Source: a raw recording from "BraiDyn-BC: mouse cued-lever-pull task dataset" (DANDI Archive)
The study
The collection pairs wide-field calcium imaging of mouse neocortex with behavioural measurements over 15 training sessions. Water-restricted, head-fixed mice learn to pull a lever with the right forelimb within 1 s of a tone and hold it for water.

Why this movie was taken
It samples training day 4 (55 of 97 trials rewarded) in a female VGluT1-Cre::Ai162 mouse, 114 days old, awake. GCaMP6s in excitatory neurons reports population calcium, not single cells, through intact skull. Olfactory bulbs are at top, visual cortex at bottom, left hemisphere on the left. Left panel: blue-excited fluorescence, fixed contrast. Right panel: blue minus violet dF/F (brighter = more active; some blood-flow signal may remain on vessels) against each pixel's 25th percentile in this clip, -6.4% (black) to +19.4% (white). Each of 199 frames averages 9 raw frames (about 0.3 s); clip 0-59.4 s; spatial scale not recorded. Tones (0.2 s): 3.9, 27.1, 39.0, 50.2, 55.5 s; water: 27.5, 39.6 s; the other three pulls were too short. Main pulling bouts: 27.4-30.4, 39.5-42.8, 44.2-45.3 s, with shorter pulls throughout, many uncued. Longest licking: 27.4-30.4, 39.3-46.1 s.

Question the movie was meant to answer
Where and when does activity across dorsal cortex change, and how does it relate to tones, pulls, licks, water and body movement?

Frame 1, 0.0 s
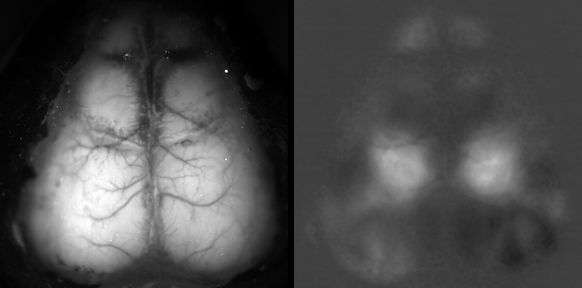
This is the dorsal neocortex of an awake mouse, with both hemispheres seen through intact skull from the olfactory bulbs back to visual cortex. GCaMP6s in VGluT1-lineage excitatory neurons brightens as spiking and synaptic input raise their calcium, so each pixel pools many cells and their processes. The sensor decays slowly, so a signal can outlast the firing behind it. Motor areas lie frontally, with limb and trunk somatosensory cortex behind them; callosal fibres and shared thalamic and neuromodulatory drive often keep the hemispheres in step. The session probes how these areas engage as a half-trained mouse links a tone to a right-forelimb pull, lick and reward. Pulling could recruit the left hemisphere more, whereas whole-body movement should recruit both.

At the start, nearly 4 s before the first tone, the cortex is already active. Two near-symmetric patches stand about 10% above baseline beside the midline, probably hindlimb and neighbouring trunk or forelimb somatosensory cortex. Frontal cortex is near baseline, the olfactory bulbs are mildly raised, and right visual cortex has patches below baseline. This bilateral focus suggests feedback from posture or limb movement. No pull or lick is registered here and the load sensor reads low body movement (0.3 of the session average), so it may be left over from a movement before the clip; one frame cannot show whether it is rising or fading.

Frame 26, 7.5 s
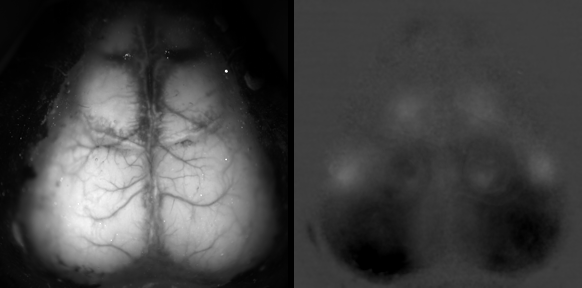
The cortex moves through several bilateral activity states within seconds, two of them before any behaviour is registered. The starting limb/trunk patches have nearly gone by 1.2 s, when visual cortex and its lateral neighbours brighten, and by 2.4 s posterior cortex is well below baseline, fitting spontaneous switching. Frontal and lateral cortex are already raised at 3.6 s, before the 3.9 s tone but just after licking starts at 3.4 s, so orofacial drive is a likely cause; the bright midline line there is probably residual sinus blood-flow or motion signal.

The tone, more licking and a short pull at 4.2-4.7 s follow. Frontal cortex peaks near 4.5 s and the limb areas at about 4.8-5.4 s, both on both sides. Frontal signal is gone by 6.3 s while the limb patches persist, consistent with continuing limb or postural feedback; a second brief pull at 5.7 s and raised body movement at 4-6 s (1.9 times average) support that. The right patch is larger, especially in forelimb cortex, so a right-forelimb pull alone explains this poorly; whole-body movement fits better.

By 7.5 s, with body movement low, the limb patches have collapsed and visual cortex is again suppressed. Weak paired frontal and lateral foci remain, possibly whisker motor and barrel cortex during whisking.

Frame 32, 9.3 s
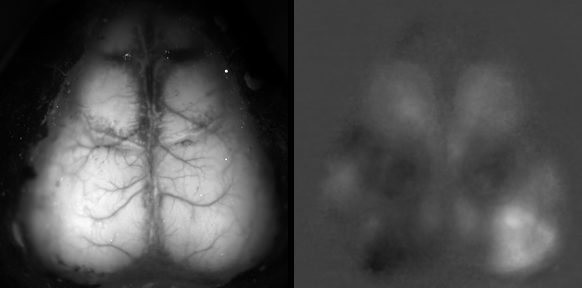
Right visual cortex switches from suppressed to strongly active while its left counterpart stays at or below baseline, the clearest break in hemispheric symmetry so far. Activity starts at the posterolateral edge by 8.1 s, then expands medially and forward to fill a broad patch by 9.3 s, with its peak in the anterior part, perhaps near a higher visual area. Because visual pathways cross, left-field input or an eye movement is a plausible cause, but a spontaneous travelling event is also possible. The patch ignores vessel outlines, so blood flow alone explains it poorly. No tone or water falls here.

The paired frontal and lateral foci first strengthen at 7.8 s, spread into a weak, wide rise at 8.1 s, then fade, fitting a brief whisking or movement episode. Anterolateral somatosensory cortex dips below baseline around 8.7-9.0 s. By 9.3 s frontal motor cortex rises again on both sides without the limb patches, perhaps reflecting renewed movement or arousal.

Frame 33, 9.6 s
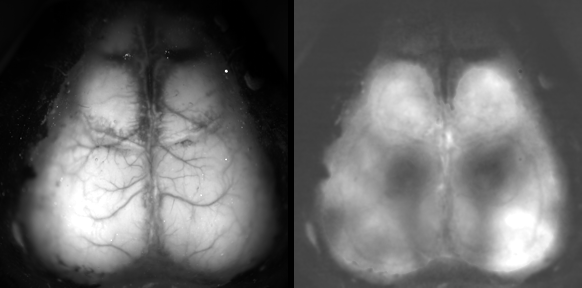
The cortex enters a broad active state within one 0.3 s step. Frontal motor cortex, already rising on both sides, gains about 10% more and is now strongly bright. Right visual cortex stays brightest, and lateral, retrosplenial and left visual cortex also climb. The blue-excited fluorescence itself rises by the same amount, while the implied change in the violet reference is only about 1% over cortex, so most of this jump is probably a real calcium rise, blurred by light scattering. The midline sinus is the exception: it brightens far more than its neighbours and its violet signal shifts too, which points to blood or vessel movement there.

A lick contact at 9.7 s falls inside this frame, so the bilateral frontal activation fits orofacial motor drive, perhaps with arousal. Both limb somatosensory areas stand out as dark islands only relative to their surroundings: they gain 3-5% and sit slightly above baseline, far less than frontal cortex. No pull is registered yet, so strong limb feedback like that at 5.1 s has not begun. Visual cortex remains asymmetric, although the left side has genuinely recovered. No tone or water falls here.

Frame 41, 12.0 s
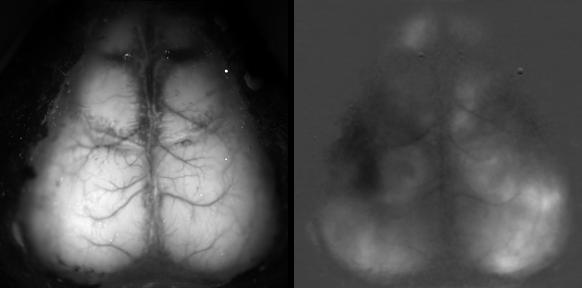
Activity passes from frontal motor cortex to limb somatosensory cortex within about 1 s, and posterior cortex then surges again, with no tone or water. Frontal cortex peaks at 9.6 s with a lick contact; by 10.5 s the limb areas have switched from dark islands to bright, near-symmetric patches about 10% above baseline while frontal cortex fades. A brief uncued pull is registered at 10.6 s and body movement at 10-12 s is above average (1.6), so motor drive followed by limb or postural feedback is a good reading. The limb areas are already active before the lever moves, so other limb or postural movement must contribute.

The olfactory bulbs rise from 10.8 s, left more than right, and peak around 11.1-11.7 s, possibly with sniffing. As the limb patches fade, both visual cortices peak together at about 11.4 s, after which the right stays higher, with separate lateral and posterior peaks. A medial frontal strip also persists only on the right, while left anterolateral cortex, probably including barrel cortex, falls below baseline. The hemispheres have thus uncoupled, although vessels now showing dark suggest that delayed blood flow contributes to the dip.

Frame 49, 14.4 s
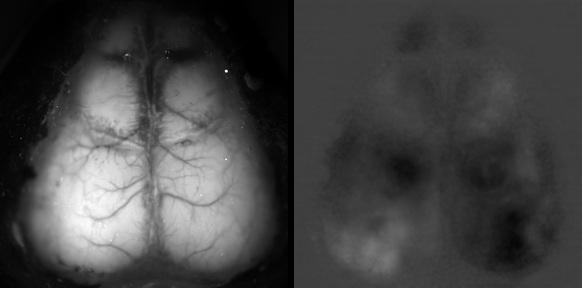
The posterior cortex leaves its active state one hemisphere at a time, then the visual asymmetry reverses. Both visual cortices are still active at 12.3 s, but the left drops below baseline by 13.2 s while the right holds on, most clearly at its posterior edge, until after 13.5 s. Both are suppressed at 14.1 s; by 14.4 s the left has rebounded above baseline in a single step while the right stays low. Independent visual input or eye movements could cause this, but no stimulus is visible, so spontaneous alternation is equally possible.

Two brief uncued pulls are registered, at 12.4 and 13.6 s. After the first, the limb patches rise weakly at 12.6 s, more on the right. Frontal motor cortex rises on both sides at 13.5-13.8 s, around the second pull and without any lick contact, then fades, so forelimb motor drive is the simplest reading. Limb somatosensory cortex gains only slightly at 13.8 s and otherwise sinks into paired dark islands, the left deeper, so a very brief pull recruits little lasting limb feedback. The olfactory bulbs swing from raised to below baseline, perhaps as sniffing ends. The left anterolateral dip has largely recovered by 12.9 s, so the uncoupling there was brief. No tone or water falls here.

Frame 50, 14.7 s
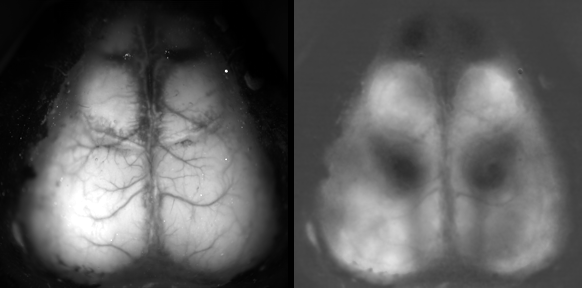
The cortex jumps into a state much like that at 9.6 s, with frontal motor cortex strongly raised on both sides while limb somatosensory cortex stays as paired dark islands. Lateral, retrosplenial and posterior cortex also climb within this single 0.3 s step. The blue-excited fluorescence rises by the same 8-11% in frontal and visual cortex and the violet reference barely changes, so the state is probably a real, widespread calcium rise; light scattered through the skull may blur its borders.

The rise is not uniform. The limb areas gain only about 3% and reach baseline, and the olfactory bulbs stay low, while anterolateral frontal cortex reaches 12-14%. A short uncued pull at 14.7-14.9 s falls in this frame, so forelimb motor drive is a likely source, perhaps with broad arousal; no lick is registered. Quiet limb areas mean that feedback from this pull is weak so far. Left visual cortex still exceeds the right, but both rise by a similar amount, so the reversed asymmetry persists on top of a shared surge. No tone or water falls here.

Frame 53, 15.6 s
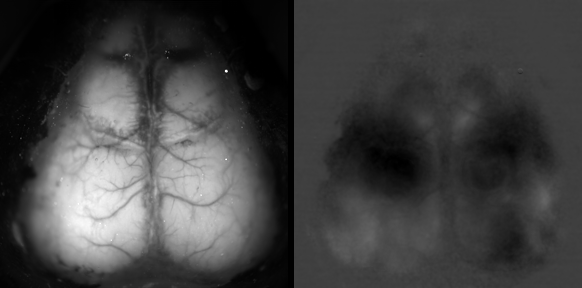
The cortex drops out of its broad active state within about 0.6 s, and limb somatosensory cortex never switches on as it did after the similar surge at 9.6 s. The state holds through 15.0 s, as the brief pull of 14.7-14.9 s ends, with limb areas only 0-2% above baseline; then frontal cortex collapses to just below baseline by 15.6 s. The fall appears equally in the blue-excited fluorescence while the violet reference hardly moves, so activity probably stopped abruptly across much of cortex. It is quick for GCaMP6s and overshoots baseline, so blood absorption that the correction missed may add to it.

The fading leaves small paired medial frontal foci, perhaps secondary motor cortex, and a right posterolateral patch, possibly auditory or higher visual cortex, both clearest at 15.3 s. Limb and anterolateral somatosensory cortex, probably including barrel cortex, then sink well below baseline, somewhat more deeply on the left. Reduced input after movement or delayed blood flow could explain this.

Left visual cortex stays slightly raised while a right visual patch falls below baseline, so the reversed asymmetry outlasts the shared surge and is probably neural. No tone or water falls here.

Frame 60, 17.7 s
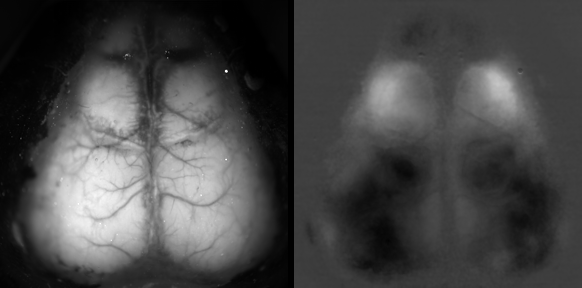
Frontal motor cortex activates strongly on both sides while limb somatosensory and posterolateral cortex, including much of visual cortex, stay below baseline. It builds on paired lateral frontal foci that appear faintly by 16.2 s, strengthen at 16.5 s, weaken by 17.1 s, then surge between 17.4 and 17.7 s. An uncued pull starts at 17.9 s, at the end of this frame, and no lick is registered, so the surge is likely motor drive that begins at or just before the pull. The foci may include anterolateral motor cortex, whose neurons respond during both licking and forelimb retraction in other mice (PMC10255067).

The limb areas first sink further, the left ahead of the right, into matched deep troughs at 16.2 s, at or below the display floor until 16.8 s, then partly recover, the right sooner. Body movement is low at 16-18 s, so quiet limb input is plausible; delayed blood flow could deepen the dip. Visual cortex is briefly active on both sides at 16.8 s, more broadly on the left, then collapses. The right falls lowest at 17.4 s, but by 17.7 s both are low, ending the left-favouring asymmetry. No tone or water falls here.

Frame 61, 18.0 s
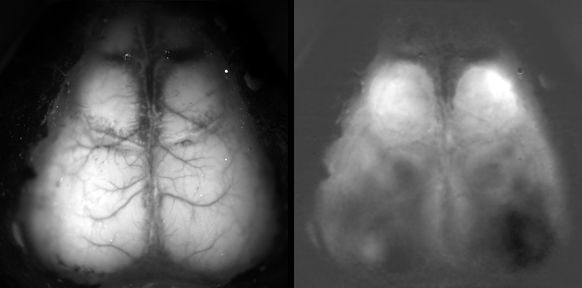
Frontal motor cortex strengthens further on both sides, and its lateral focus on the right now reaches the top of the display range. This continues the surge that began before 17.7 s and now coincides with an uncued pull that lasts from 17.9 to 18.6 s, so motor drive is the likely source.

The wider rise across somatosensory and retrosplenial cortex is also probably mostly neural. Blue-excited fluorescence climbs by 8-10% in frontal, limb and forelimb cortex, matching the corrected signal, and the violet reference changes by only about 1%. The midline sinus is less secure, because its violet signal changes by several per cent.

Limb somatosensory areas still look like dark islands against their brighter surroundings, but they have gained 6-8% in this one step and stand above baseline, so limb feedback is starting. Forelimb cortex is higher on the left, as expected for a right-forelimb pull. Right posterolateral visual cortex stays below baseline while a small left visual patch rises above it, so the left-favouring asymmetry was interrupted at 17.7 s rather than ended. No tone or water falls here.

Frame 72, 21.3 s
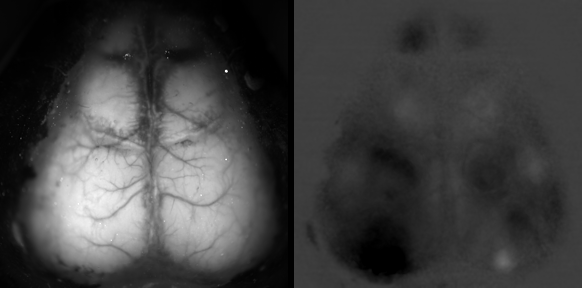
The cortex repeats the frontal-to-limb-to-posterior sequence of 9.6-12.0 s, again without a tone or water but with recorded movement: an uncued pull at 17.9-18.6 s, licking at 18.5-18.7 s and the strongest body movement of the clip (2.5 times average at 18-20 s). By 18.6 s frontal activity is falling while both limb somatosensory areas have switched from dark islands to active patches; they peak at 18.9 s and stand out best at 19.2 s, when frontal cortex is near baseline. This supports motor drive followed by limb and postural feedback. Forelimb cortex is 2-4% higher on the left through the pull, though both sides are active. The olfactory bulbs rise late, as before, possibly with sniffing.

Visual cortex activates with the limb areas but out of step between hemispheres: the left peaks near 19.2 s, the right overtakes it by 20.1 s, and the left then plunges into a deep trough, leaving only a small right posterior focus by 21.3 s. Eye movements or spontaneous alternation could explain this.

Lateral frontal cortex dips at 19.8 s, perhaps partly from delayed blood flow, since vessels and the midline sinus also darken. Weak paired frontal and lateral foci return at 20.7 s, resembling the possible whisking pattern at 7.5 s, then fade as the limb areas and bulbs sink below baseline.

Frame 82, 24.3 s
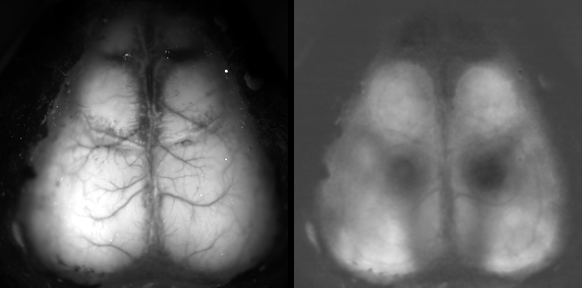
Visual cortex switches on first, on both sides, at 24.0 s, and frontal motor cortex joins it at 24.3 s, nearly 3 s before the next tone, while limb somatosensory cortex stays as paired dark islands. The visual step is over 10% within one frame, while frontal cortex has barely changed. The frontal step follows in the next frame as visual cortex holds steady. Blue-excited fluorescence shows both steps at nearly full size, so a staged neural event is convincing. No pull or lick is registered and body movement is below average at 22-26 s, so internal arousal, eye or whisker movement fits better than limb movement.

Earlier, left visual cortex swings from its trough to a strong, patchy peak by 21.9 s, while the right activates mainly along its posterolateral edge. Limb and anterolateral somatosensory cortex fall into deep bilateral troughs at the same time, so posterior activation and somatosensory quieting coincide; delayed blood flow could deepen the dip. The limb troughs largely recover by 22.8 s, just after a brief uncued pull at 22.6 s, but the right dips again and outlasts the left through 23.7 s.

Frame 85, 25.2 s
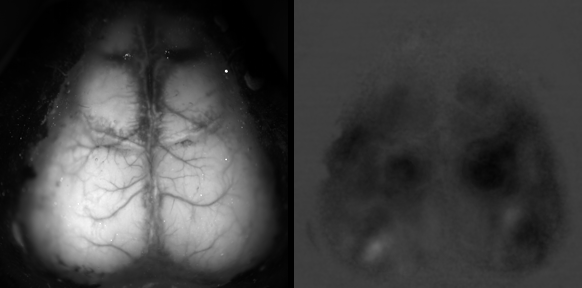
The broad active state collapses within about 0.9 s, and visual cortex leaves it first, as it had entered it first. By 24.6 s visual activity has dropped by about half on both sides, with a local dip already forming in right posterolateral visual cortex, while frontal motor cortex and the medial posterior strips, probably retrosplenial cortex, hold up better. Such a regional order is hard to explain by a shared artefact, so visual cortex probably did disengage early. Nearly everything else falls by 24.9 s. That drop is quick for GCaMP6s, but it is carried by the blue-excited fluorescence with little change in the violet reference, so an abrupt stop in firing, with some uncorrected blood absorption, is more likely than a vanished offset.

Limb somatosensory cortex again never switches on, and no pull or lick is registered. By 25.2 s it lies in paired troughs, deeper on the right, and lateral cortex sinks with it, perhaps from reduced input or delayed blood flow. Only compact visual foci survive, the left stronger than the right, suggesting local residual activity. No tone or water falls here, so the cortex quiets about 2 s before the next cue.

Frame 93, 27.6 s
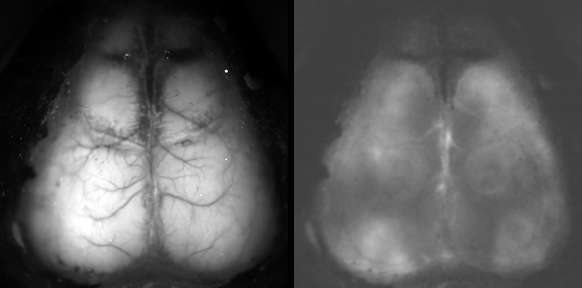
The cortex shifts from a medial-and-frontal state into the first rewarded trial. From 25.5 s paired lateral frontal foci brighten as somatosensory cortex sinks. By 26.1 s probable retrosplenial cortex is active on both sides while limb, lateral and visual areas lie in deep troughs. Retrosplenial cortex is a node of the rodent default-mode network (PMC12934715), so this opposition may reflect a similar internal state, though delayed blood flow may deepen the troughs. Visual cortex then recovers, left first, and frontal activity is strong by 26.7 s. It precedes the 27.1 s tone and any recorded lick or pull, so it cannot be a response to the cue.

At 27.3 s, just after the tone, frontal activity has fallen and no distinct auditory focus appears. As pulling and licking begin at 27.4 s and water arrives at 27.5 s, the limb islands fill in, gaining about 6-7% on both sides, and a compact focus appears in left anterolateral limb cortex, probably forelimb, about 11% above baseline against 7% at the matching right site. That fits right-forelimb pulling on top of bilateral drive. The bright midline sinus and vessel edges are less certain, because motion or blood flow alters them.

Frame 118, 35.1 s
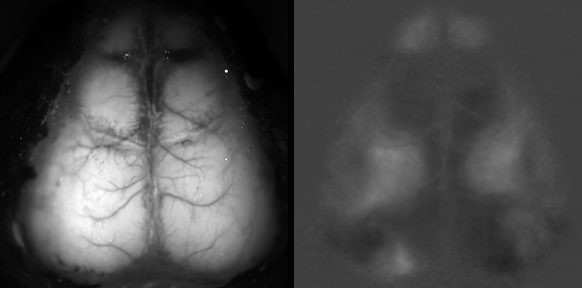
Limb somatosensory cortex is now active on both sides for over 6 s, but in three waves rather than one steady state. The first, peaking at 28.8 s during the pull and licking of 27.4-30.4 s, comes with frontal and anterolateral activity, fitting combined forelimb, orofacial and postural movement (body movement 1.9 at 28-30 s). The left patch is brighter medially, probably toward hindlimb cortex, but the right one spreads toward forelimb cortex, so the earlier left forelimb bias did not last. A second wave peaks near 31.5 s after the main bout, when only a lick contact at 31.3 s is registered; continuing posture or limb movement may drive it. The patches then sink to about 2-4% by 33.3 s.

A third wave begins at 33.6 s with renewed licking (33.6-34.3 s) and a brief pull at 34.3 s, and peaks near 34.5 s. Frontal cortex had faded by 30.0 s and formed paired troughs by 32.7 s; it rises only weakly here. The sinus brightens too, but the limb rise is also present in blue-excited fluorescence.

The olfactory bulbs are raised by 30.3 s, dip at 33.0-33.9 s and return, possibly with sniffing. Left visual dominance gives way to a right posterolateral peak at 32.7 s; by 35.1 s only a small left focus remains and the limb patches are weakening.

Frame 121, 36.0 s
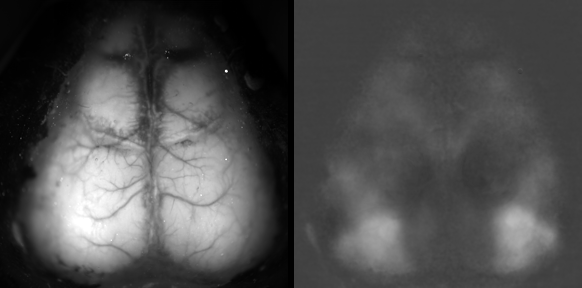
Limb somatosensory cortex ends its prolonged active period and visual cortex takes over on both sides, 3 s before the next tone. The limb patches fade stepwise and lie near baseline at 35.7-36.0 s, consistent with limb or postural feedback ending while GCaMP6s decays; no pull or lick is registered after 34.3 s. The olfactory bulbs fade with them, perhaps as sniffing stops.

Right visual cortex begins first, filling in from its posterolateral side at 35.4-35.7 s while the small left focus weakens. Both sides then surge within 0.3 s into matched patches with sharp medial edges, probably near the border with quiet retrosplenial cortex. This confinement, with a blue-fluorescence rise of about 6% on each side, makes a neural source convincing. The symmetry fits shared arousal, eye movement or spontaneous drive better than one-sided visual input.

Frontal cortex deepens into paired troughs by 35.7 s, then rises weakly with lateral cortex, also in the blue-excited signal.

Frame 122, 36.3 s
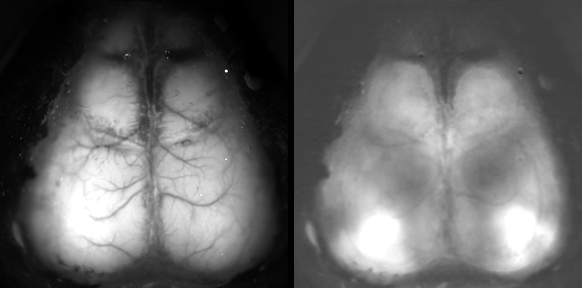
Visual cortex intensifies on both sides and reaches the top of the display range, while frontal motor cortex joins it within 0.3 s. The visual rise continues the surge already under way at 36.0 s. Blue-excited fluorescence rises with it in every region, by about 9-12% in visual and 7-11% in frontal cortex, and the violet reference barely changes outside the midline, so the broad activation is probably neural. The midline sinus alone shows a clear blood-flow or motion contribution.

Frontal cortex gains far more than the olfactory bulbs, and its signal extends into a medial band between the limb areas, probably secondary motor or cingulate cortex. Limb somatosensory areas look like dark islands, the right deeper, but only against their brighter surroundings: they too gain 5-6% and lie above baseline, partly perhaps through scattered light.

This resembles the visual-frontal state at 24.3 s, again with visual cortex leading, and with stronger activity. Here licking is registered from 36.4 s, within this frame, so orofacial drive probably adds to the frontal rise, while visual cortex began before the lick. The next tone is 2.7 s away, so this is not a cue response.

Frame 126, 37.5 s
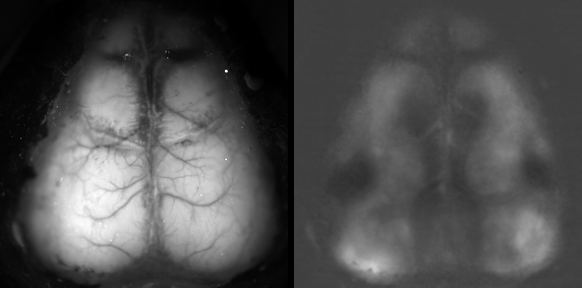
The broad visual-frontal state breaks up region by region, leaving a lateral band of activity on each side. Visual cortex falls from its peak by 36.6 s, and its lateral part falls faster on the left. By 37.5 s the left keeps mainly a bright posterior edge, while the right holds a broader lateral patch. The hemispheres thus shared the surge but not its decay, perhaps through different local drive or eye movement.

Medial frontal and retrosplenial cortex drop close to baseline by 37.2-37.5 s, while lateral frontal cortex stays about 5% above it. Licking at 36.4-36.7 s and again at 37.4-37.6 s makes sustained tongue and jaw drive of anterolateral motor cortex a plausible reason; similar cortex responds to licking in other mice (PMC10255067). Limb somatosensory cortex stands out again on both sides, but mostly because its surroundings fall away; its own rise after 36.9 s is small. Body movement is above average at 36-38 s (1.6) although no pull is registered, so some postural feedback is likely.

Paired troughs form behind and lateral to the limb areas, left first, deepening by 37.5 s. They probably include barrel cortex, and reduced whisker input or delayed blood flow could explain them. The next tone is 1.5 s away.

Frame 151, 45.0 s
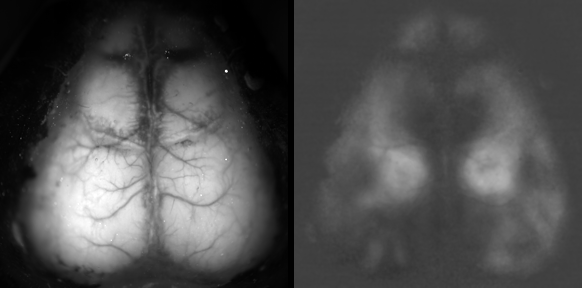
The second rewarded trial drives frontal and limb cortex again, this time from a quiet cortex. At 38.7 s, just before the 39.0 s tone, frontal cortex is at or below baseline and only the olfactory bulbs and weak limb patches stand out. Lateral frontal cortex rises from 39.3 s, as licking begins, and by 39.9 s, after the pull at 39.5 s and water at 39.6 s, frontal and anterolateral cortex are strongly active on both sides. Unlike the first rewarded trial, this activation appears after the cue, but tone, licking, pulling and water come too close together to separate. The sinus also brightens, but the bulbs fall meanwhile, so a regional neural response is likely.

Frontal activity weakens by 41.4 s although pulling and licking continue, tying it more to movement onset than maintenance. Limb somatosensory cortex instead peaks twice: near 41.7-42.0 s late in the pull, and at 43.5-43.8 s between pulls while licking continues. It then fades by 45.0 s during the pull of 44.2-45.3 s. Pull alone therefore explains it poorly; continuing postural or limb feedback fits better. Right forelimb cortex reaches about 14% at 42.0-43.2 s against 5-8% on the left, the opposite of what a purely right-forelimb source predicts. Left visual cortex goes quiet by 42.6 s while right posterolateral activity persists.

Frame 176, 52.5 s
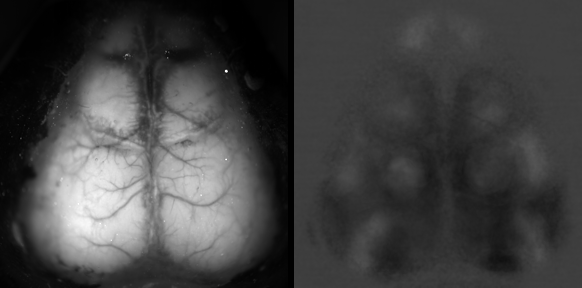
Limb somatosensory cortex stays engaged until licking ends at 46.1 s, then a visual-frontal state replaces it before the next tone. The limb patches regain strength by 46.2 s, so their fading at 45.0 s was temporary. They outlast anterolateral activity at 47.4 s, then approach baseline by 48.6 s as both visual cortices and a left lateral focus, probably barrel cortex, activate.

At 49.8-50.1 s, visual, retrosplenial and medial frontal cortex are strongly active around paired dark limb islands, with body movement low just before (0.3). The 50.1 s frame may overlap the 50.2 s tone, but this state began earlier, so internal state or whisking is a likelier driver than the cue. The rise is present in the blue-excited signal of both hemispheres. Lateral frontal cortex surges only at 50.4 s, together with licking (from 50.3 s) and the too-short pull (50.4-51.1 s), so the action-related part can be told from the earlier state.

By 51.3 s limb cortex has switched on with frontal and anterolateral cortex, while retrosplenial cortex quiets. Activation on both sides, without a left bias, again fits whole-body movement. Unlike the rewarded trials, it does not last: by 52.5 s most cortex is below baseline, with only a small left limb focus and weak frontal and lateral foci.

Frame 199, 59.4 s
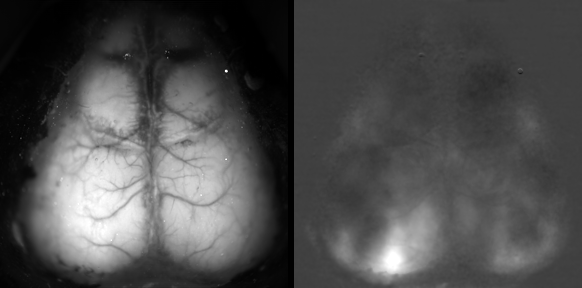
The final tone and too-short pull recruit the frontal-to-limb sequence again, this time without water. Somatosensory cortex first sinks into broad bilateral troughs at 53.7 s. Lateral frontal cortex then rises at 54.0-54.3 s, with retrosplenial cortex and a brief visual response, before any recorded lick or pull. Licking starts at 55.0 s, so frontal engagement again precedes the 55.5 s tone and part of it is already orofacial by then. A bright sinus at 54.9 s makes the midline part less secure.

At 55.8 s, as the pull begins, frontal, anterolateral and limb cortex are active on both sides while retrosplenial cortex falls to baseline. The limb patches persist through 57.0 s, strengthen slightly with a brief pull at 57.6 s and stand alone at 58.2 s, when frontal cortex has fallen to or below baseline. Sustained limb activity therefore does not require reward, contrary to the contrast suggested at 52.5 s; raised body movement at 56-58 s (1.8) supports continuing limb or postural feedback. The right patch again spreads toward forelimb cortex, arguing against a purely right-forelimb source.

As limb cortex fades, visual cortex takes over from 58.5 s: the right leads at 58.8 s, then the left overtakes it. By 59.4 s limb signal is only about 2% and the left has an intense posterior focus, probably primary visual cortex, with a weaker right response. Eye movement, visual input or spontaneous drive could explain this asymmetry.

